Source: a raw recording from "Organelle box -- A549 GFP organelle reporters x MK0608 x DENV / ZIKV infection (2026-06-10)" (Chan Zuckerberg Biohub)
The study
Live A549 human lung adenocarcinoma cells, each well carrying one GFP organelle marker and one mCherry virus reporter, are filmed with or without dengue or Zika virus, and with MK-0608 (an inhibitor of viral genome replication) or DMSO vehicle.

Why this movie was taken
It is one of 16 fields of well D6, Zika virus plus 30 µM MK-0608. Companion wells with this marker are Zika plus DMSO (C6), uninfected plus MK-0608 (01) and uninfected plus DMSO (02). Top left: GFP-G3BP1, a stress granule marker, maximum projection that may not span the whole cell depth. Top right: label-free phase, one plane. Bottom left: mCherry pAL17, the Zika translocation sensor; from general knowledge, such sensors are ER-anchored and move into the nucleus when cut by viral protease. Bottom right: merge, GFP green, mCherry magenta. Spinning-disk confocal; 4 frames at 0, 6, 12 and 18 h after the first, which came an unspecified few hours after virus addition; dose not given. 0.352 µm per pixel; gamma 0.7, fixed contrast, bright parts can saturate. No bleaching, drift or focus correction; cells can move, divide or detach unseen between frames. Fields of one well may overlap.

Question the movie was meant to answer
In cells given Zika virus and MK-0608, do the distributions of G3BP1 and the virus sensor, or cell appearance, change over 18 h, and in which cells?

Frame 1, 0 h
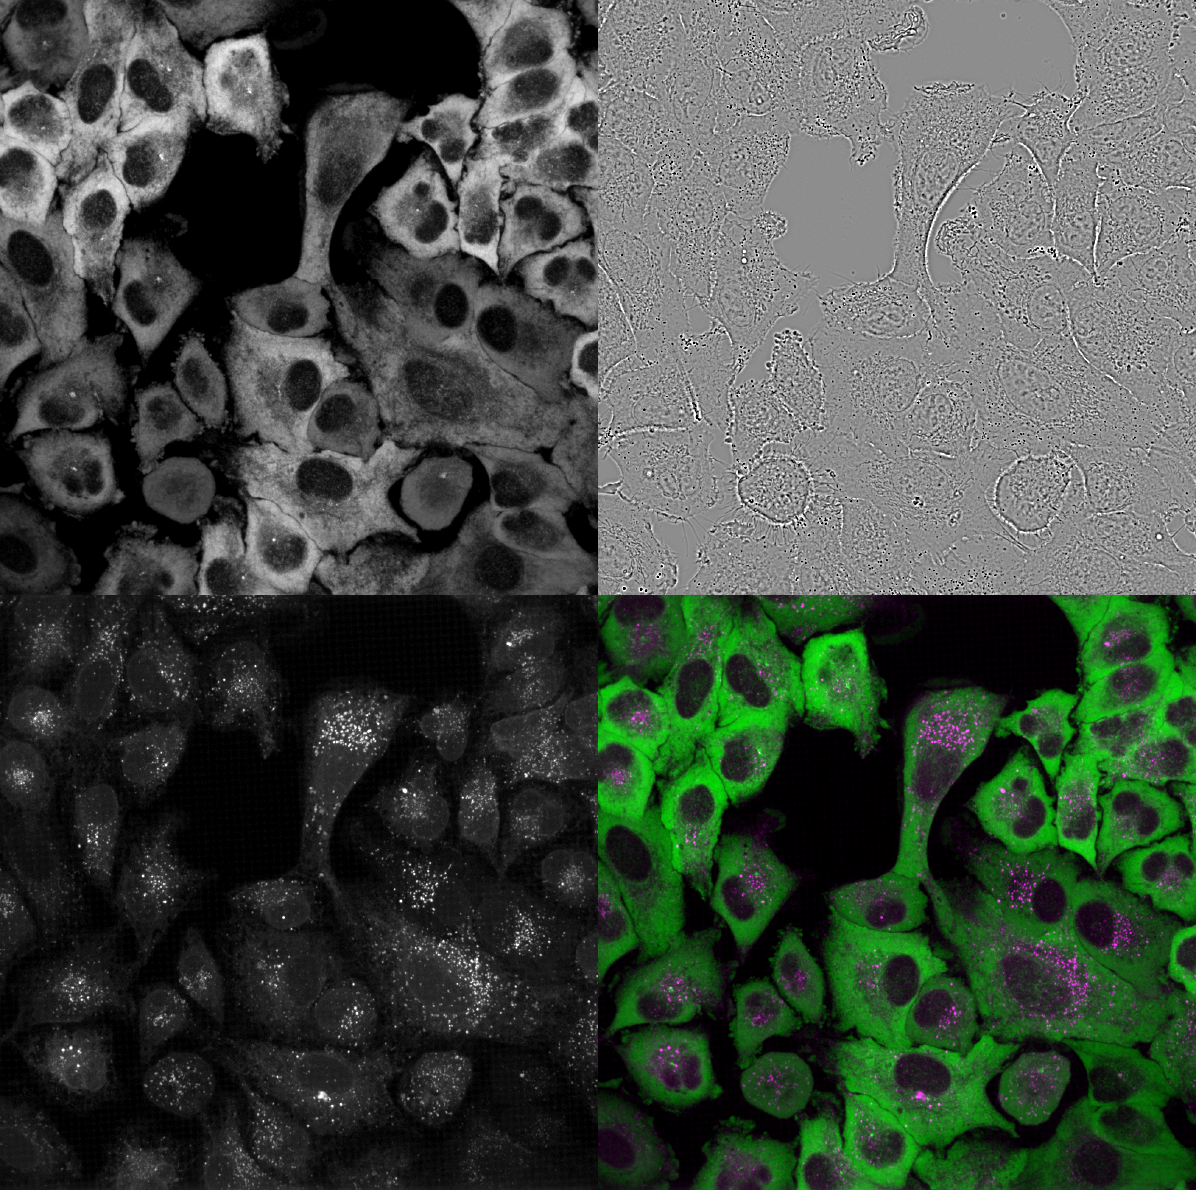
These A549 lung epithelial cells report two sides of a Zika infection. G3BP1 is an RNA-binding protein that normally stays dissolved in the cytoplasm; when stress stalls translation, it condenses with untranslated mRNA into stress granules, although flaviviruses are known to blunt this response. The pAL17 sensor is probably ER-anchored until the viral NS2B-NS3 protease cuts it and frees mCherry to enter the nucleus. MK-0608, a nucleoside analogue, blocks viral RNA synthesis, so incoming genomes could be translated but should not be amplified into abundant protease. The test is whether any cell escapes that block over 18 h.

At this point the cells look largely unstressed. G3BP1 fills the cytoplasm smoothly and is excluded from most nuclei, its level varying from cell to cell. Several cells hold one or a few small spots beside the nucleus, too sparse for a typical stress granule response. The sensor gathers mainly in perinuclear puncta, perhaps lysosomes holding acid-resistant mCherry, and no nucleus clearly outshines its cytoplasm, so there is no obvious cleavage. Two rounded cells with retraction fibres and G3BP1 throughout are probably in mitosis, their nuclear envelopes gone. Most others are spread and attached, some with lobed or multiple nuclei. Infection itself cannot be confirmed from this frame.

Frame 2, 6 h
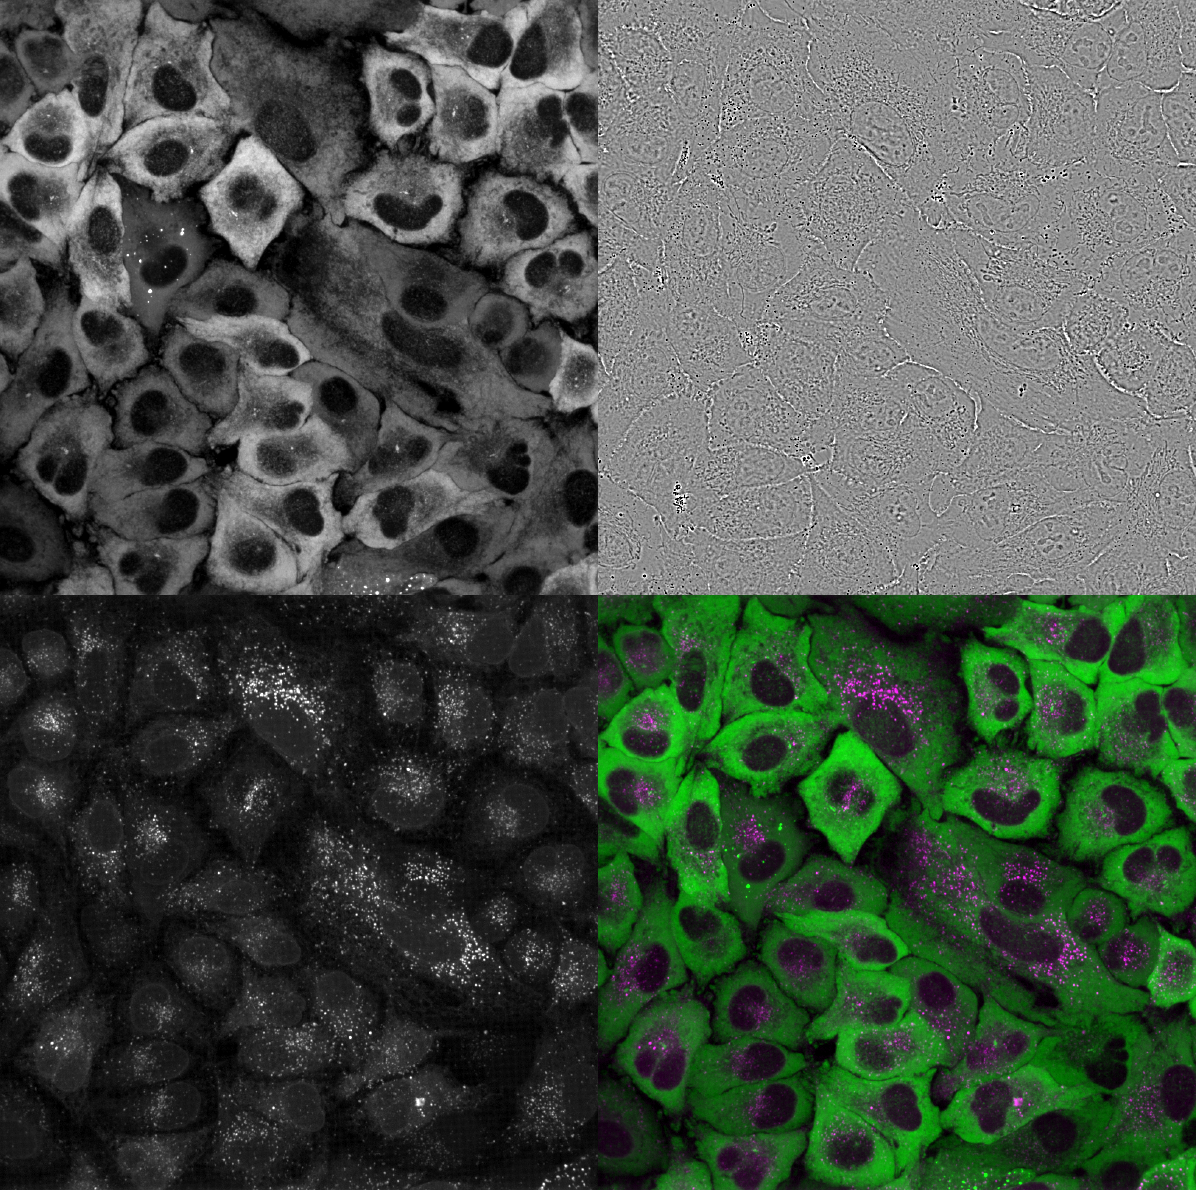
Two cells now carry a stress-granule-like response that no cell showed at the start. Near the left side of the former gap, one cell holds about ten bright, compact G3BP1 foci scattered through its cytoplasm, and a cell cut off by the lower edge holds many more. In the first, the foci do not overlap the sensor puncta, so G3BP1 has probably condensed with stalled mRNA. Its diffuse G3BP1 is dim, from depletion or simply low expression. Because its neighbours stay smooth, the trigger seems cell-autonomous: perhaps viral RNA sensed by PKR, or stress unrelated to Zika.

The sensor gives no clear sign of protease in either cell, remaining in puncta without a distinctly bright nucleus. Elsewhere it also stays mostly perinuclear, with only faint nuclear haze, consistent with MK-0608 restraining replication, or with little infection. The population remains healthy: spreading and migrating cells have closed the gaps, and neither rounded cell persists in that form.

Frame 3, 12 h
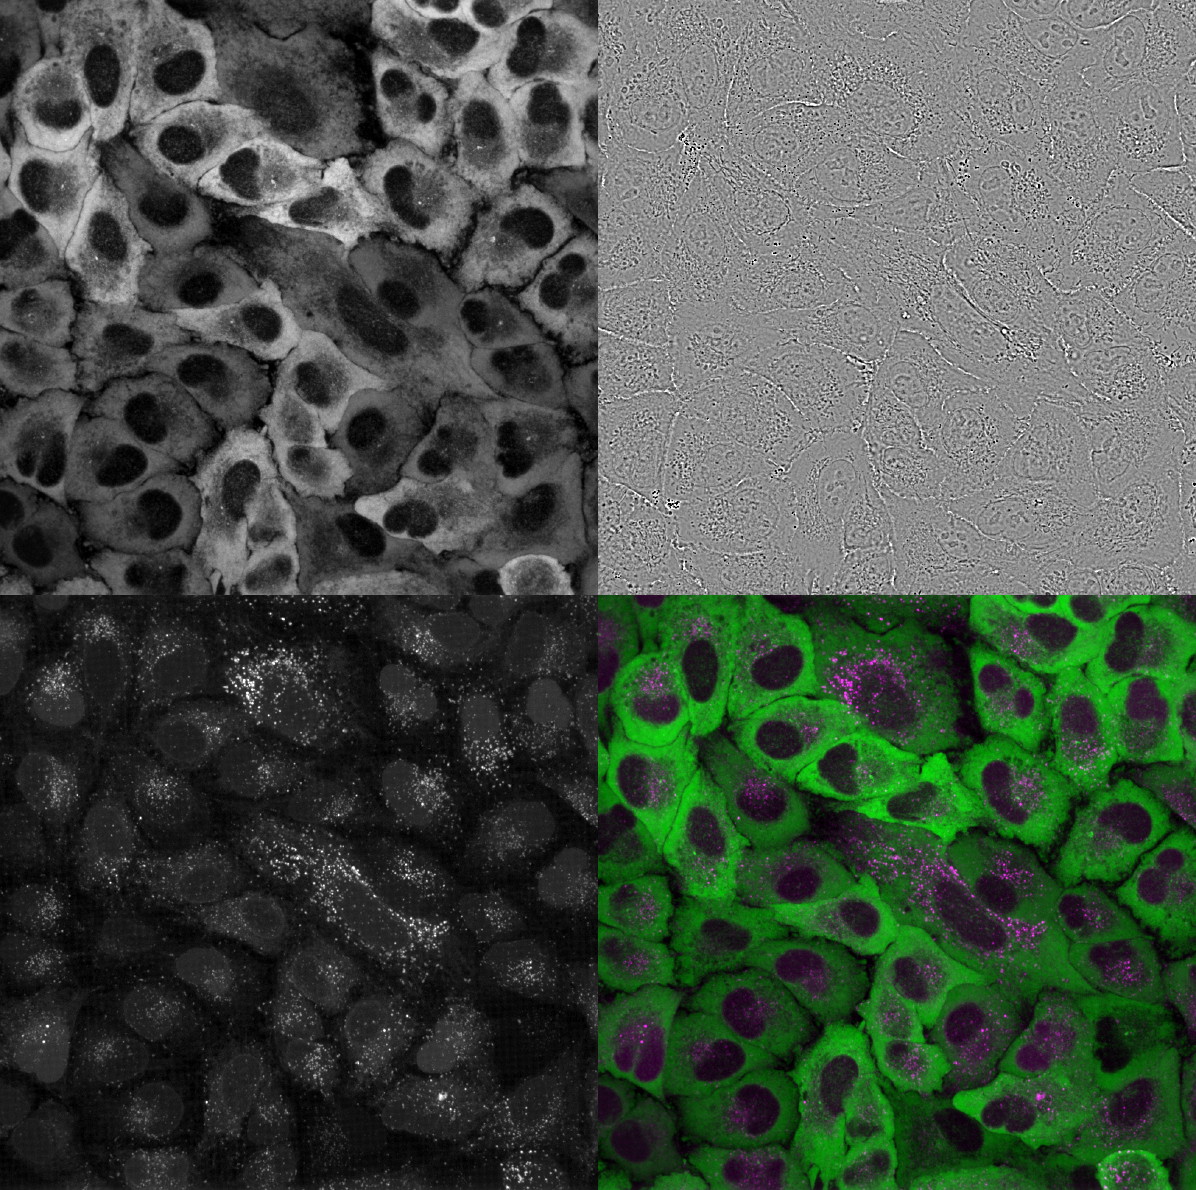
The virus sensor has begun to leave the cytoplasm for the nucleus, so the block on viral protease is probably starting to slip in some cells. In about half of the sampled nuclei the smooth mCherry is now more than 1.5 times the surrounding cytoplasm, against about a fifth at 6 h, and some lobed nuclei are among the clearest. Perinuclear puncta remain, and other cells still keep a cytoplasmic haze. The uninfected companion wells, with or without MK-0608, show no such shift over the same hours, which makes simple leakiness, ageing of the reporter or a drug effect less likely than viral cleavage. In the examined vehicle-treated Zika fields most nuclei are already sensor-bright, so MK-0608 appears to delay the infection here without fully stopping it.

The G3BP1 response has meanwhile subsided. The dim cell beside the former gap, recognised by its low G3BP1 and its neighbours, is probably the smooth one now seen close to its old place. Its foci are gone while it stays spread, so its granules have probably dissolved as translation resumed. The fate of the granule-bearing cell at the lower edge is unknown. No cell here holds a field of bright foci, so the early sensor-positive cells have not visibly condensed G3BP1. The layer remains attached. One compact, G3BP1-rich cell at the lower edge, probably the one partly visible at the field corner before, may be loosening or simply small.

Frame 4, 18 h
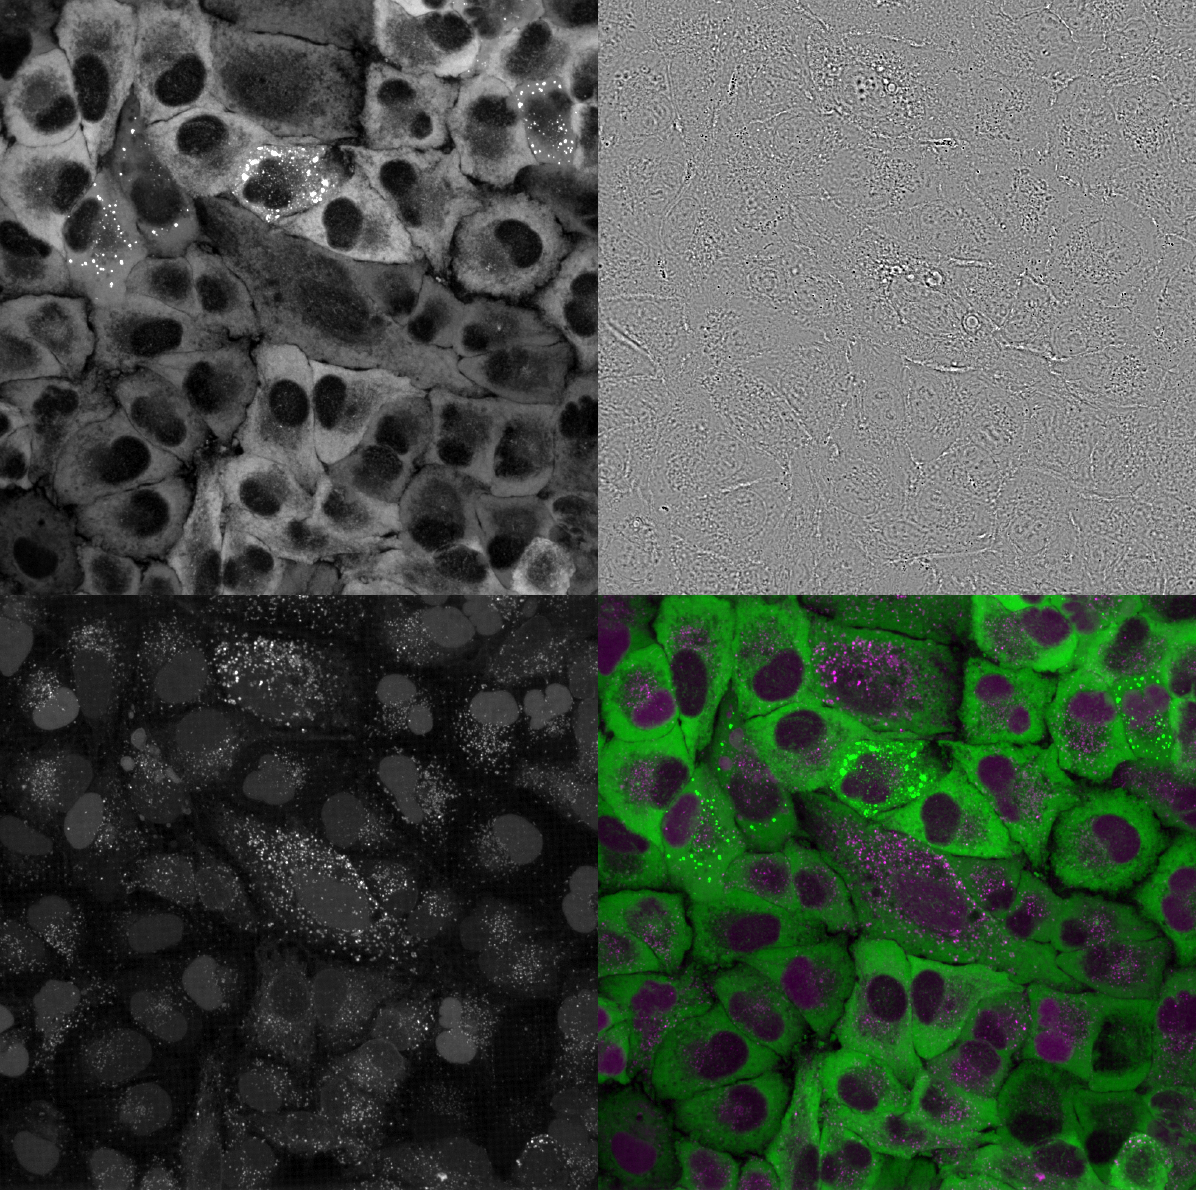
Most cells now send the sensor into the nucleus, so viral protease has probably become active across much of this drug-treated layer. About 30 of 36 sampled nuclei exceed their cytoplasm by more than 1.5-fold. The median nucleus-to-cytoplasm ratio has doubled since 12 h, from about 1.5 to 3, because nuclear mCherry rose by roughly 40% while the cytoplasmic haze fell by about a third. That reciprocal shift fits release of an ER-anchored, nuclear-targeted reporter, a design validated with Zika protease in other work (PMC9640912), better than rising expression. Uninfected wells show no such shift. A second field of this well follows the same late course, whereas the examined vehicle-treated Zika fields reach it by 12 h. MK-0608 therefore seems to slow the infection.

G3BP1 condenses again in four clear cells: one packed with large granules above the big flat cell, a left-hand neighbour pair and one near the right edge; a possible fifth, near the top, has a few small foci. Three of the four have clearly sensor-filled nuclei, but most sensor-positive cells have no granules. Viral RNA sensed by PKR could drive this, while Zika may suppress granules in the others. The exception is the dim cell of the pair, probably the earlier granule-bearer. Its main nucleus is only weakly labelled, but smooth mCherry-filled bodies up to about 5 µm across, absent at 12 h, now lie beside it. They may be micronuclei or engulfed fragments.

Two large, puncta-rich cells show phase vacuoles, perhaps swollen endolysosomes or ER. The compact lower-edge cell has a defined nucleus, arguing against prolonged mitosis. The layer remains attached.

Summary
G3BP1 stays diffuse in the cytoplasm until stalled translation drives it into stress granules, and the pAL17 sensor should send mCherry into the nucleus only after viral protease cuts it. At 0 h, G3BP1 was smooth apart from sparse juxtanuclear spots, and the sensor lay in cytoplasmic haze and perinuclear puncta, probably lysosomes. By 6 h the cells had closed the gaps and two carried stress-granule-like foci, but nuclear sensor had not risen. At 12 h the foci were absent, and about half of the sampled nuclei exceeded their cytoplasm by more than 1.5-fold. By 18 h about five in six did, and the median ratio had gone from about 1.1 at 6 h to 1.5 and then 3 as the cytoplasmic haze fell. Four cells then held bright G3BP1 foci, three of them with clearly labelled nuclei. The uninfected fields examined showed neither change, and the vehicle-treated Zika fields showed both more strongly, with the sensor shift earlier. MK-0608 therefore probably delayed the infection, by roughly six hours or more, without fully blocking it. Nearly all cells stayed attached.

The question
Largely answered. The sensor moved into the nucleus in about half the cells by 12 h and most by 18 h, and a second field of the same well also shifted by 18 h. G3BP1 redistributed in few cells: two at 6 h, none at 12 h and four clearly at 18 h. Cell appearance changed little beyond gap closure and vacuoles in two large cells. Viral cleavage is the best explanation for the sensor shift, because it is absent from the uninfected wells with and without drug. In the two vehicle-treated Zika fields examined, most nuclei were sensor-bright by 12 h and many cells held granules by then. Infection is not independently marked, each condition is one well, and dose is unknown, so the size of the drug's effect remains uncertain. MK-0608 is a fairly weak inhibitor of Zika in cell culture (PMC4862633), which fits a partial block.

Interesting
1. Stress granules may cycle in single cells. A dim cell probably had foci at 6 h, none at 12 h and foci again at 18 h, which could reflect PKR and an eIF2α phosphatase switching translation off and on. The foci could instead be RNase L-dependent bodies, small G3BP1 foci that double-stranded RNA induces in A549 cells (PMC7008361). Confidence in the cycle is low, because six-hour gaps weaken the cell's identity. Imaging every 10 minutes, PKR and RNase L knockouts and poly(A) RNA staining would test it.

2. Protease activity spreads much further than granules. At 18 h most nuclei held sensor, yet only four cells had clear foci, and three of these were sensor-positive. That fits a report that only about 10% of Zika-infected cells form granules (PMC6613768). Double-stranded RNA and NS3 staining, a cleavage-dead sensor and an NS2B-NS3 inhibitor would show whether granule cells differ in viral load.

3. At 18 h the dim granule-bearing cell had smooth mCherry-filled bodies beside a weakly labelled nucleus. They could be micronuclei, nuclear fragments or engulfed debris. Their presence is clear, their identity a guess. A DNA dye and lamin staining would tell.

